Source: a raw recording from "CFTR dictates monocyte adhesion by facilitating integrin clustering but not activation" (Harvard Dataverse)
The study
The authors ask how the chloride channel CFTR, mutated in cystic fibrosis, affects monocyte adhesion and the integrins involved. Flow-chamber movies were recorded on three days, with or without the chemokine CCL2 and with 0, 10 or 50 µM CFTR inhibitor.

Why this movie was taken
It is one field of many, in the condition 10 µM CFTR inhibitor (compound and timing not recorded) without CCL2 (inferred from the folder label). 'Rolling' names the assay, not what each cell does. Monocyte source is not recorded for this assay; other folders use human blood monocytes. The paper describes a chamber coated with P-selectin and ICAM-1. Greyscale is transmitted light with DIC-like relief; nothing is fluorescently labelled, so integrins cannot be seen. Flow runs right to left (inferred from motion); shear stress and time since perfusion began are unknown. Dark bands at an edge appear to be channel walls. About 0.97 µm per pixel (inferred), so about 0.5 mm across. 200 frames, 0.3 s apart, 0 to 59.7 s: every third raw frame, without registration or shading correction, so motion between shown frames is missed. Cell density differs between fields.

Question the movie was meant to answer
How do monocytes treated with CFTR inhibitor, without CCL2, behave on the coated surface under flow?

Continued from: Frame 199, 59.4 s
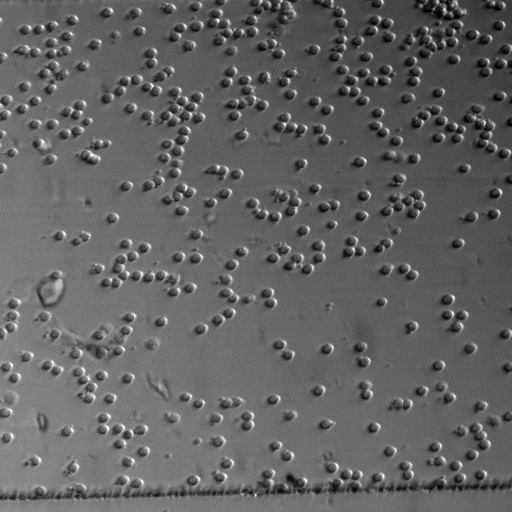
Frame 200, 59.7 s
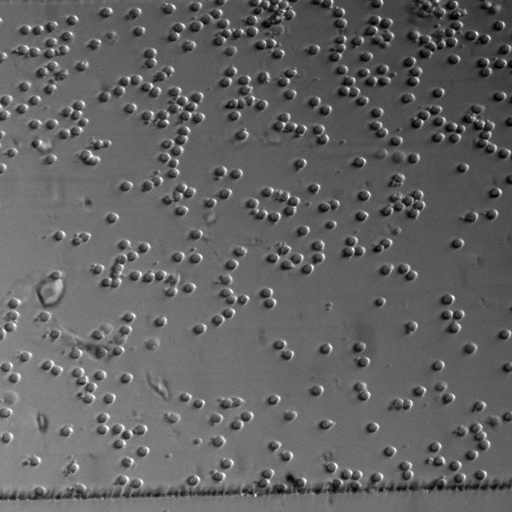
Individual monocytes are still breaking loose and re-tethering within 0.3 s, so the recording ends with adhesion turning over rather than settling into arrest. A blurred cell beside the mid-field ring of cells appears to pass a debris-bearing neighbour and is sharp about 40 µm downstream, on the ring's open side. That suggests recapture near held cells, but it is too recent to call stable. Elsewhere a trio loses its leading cell while the other two barely move; no clear counterpart appears nearby, so it was probably released into the stream. In the crowded group upstream of the sparse strip, two members slip roughly 10–20 µm while their neighbours stay, and nearer the lower wall one of a touching pair skips about 18 µm.

Such unequal failure fits a few short-lived selectin bonds per cell, though none is visible. Most other cells shift only a micrometre or two and stay round. The longer holds seen earlier leave integrin involvement, and any CFTR effect, unresolved.

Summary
Monocytes under flow hold the coated surface through bonds that must re-form as fast as they break. Slow rolling suits P-selectin binding PSGL-1, and lasting arrest would normally need activated integrins; neither is visible here. The surface was already populated at 0 s and gained about a quarter more cells by 59.7 s, so capture outpaced release. Trackable cells moved mostly at about 1–4 µm/s (median about 2 µm/s throughout), with skips of tens of micrometres and stops of up to seconds.

From about 13.5 s, groups dominated the changes. They stood or crept, tore loose, and re-caught downstream, often beside held cells or debris. Most of a cluster of about nine monocytes was lost within roughly a second (29.4–30.6 s), and a dense group slipped repeatedly from 42.6 to 53.4 s, shedding members. Groups probably carry more drag than their few tethered cells can bear.

A minority, at least a dozen cells, never visibly moved, including the mid-field pair, an isolated pair downstream and several single cells, present in the same places from 0 to 59.7 s. None flattened. Turnover continued to the end.

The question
Monocytes treated with 10 µM CFTR inhibitor, without CCL2, mainly roll, skip and re-tether, while a minority stay firmly attached for the full minute. The movie answers this descriptive question clearly for one field: 0–9.0 s shows slow rolling, 29.4–30.6 s and 42.6–53.4 s show group release, and comparing 0, 19.2, 34.5, 48.0 and 59.7 s identifies the held cells.

It does not show what CFTR inhibition does. One untreated field of the same day, also without CCL2, rolled at the same median speed (1.9 µm/s), with about 28% of 3 s tracks nearly still against 20% here. In single fields with CCL2, 70–80% were nearly still, with or without inhibitor. That fits chemokine-triggered arrest, but one field per condition, at differing cell densities, cannot measure an inhibitor effect; replicate fields at 0, 10 and 50 µM and known shear are needed. Nor does the movie show whether integrins, dense P-selectin or nonspecific sticking holds the minority. Integrins remain possible without CCL2, since P-selectin alone can activate them in neutrophils (PMC9692129). Crowding and debris also affect the behaviour.

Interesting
1. Groups fail cooperatively (15.3, 30.0, 43.8 s). Load may pass to the remaining tethers as bonds break. The behaviour is clear; the mechanism is a moderate-confidence guess. Breaking one load-bearing tether does make rolling neutrophils jump forward (PMC4928115). Test: measure release against group size, at several shear stresses and cell densities.

2. Released cells often stop beside held ones (20.4, 24.0, 57.3 s). This could be contact, disturbed flow, or L-selectin–PSGL-1 tethering between cells. Confidence is moderate, because crowding alone creates encounters. Test: compare stopping sites with randomised positions, then block L-selectin, or substitute inert beads of cell size for the held cells.

3. A few long-held cells near the lower wall look drawn out on the upstream side, most clearly at 59.7 s. This could be a membrane tether sharing drag, early polarisation, or attached debris; it refines my "round" description. Confidence is low. Test: image a membrane dye at high magnification, and compare integrin-blocking with P-selectin-blocking antibodies.

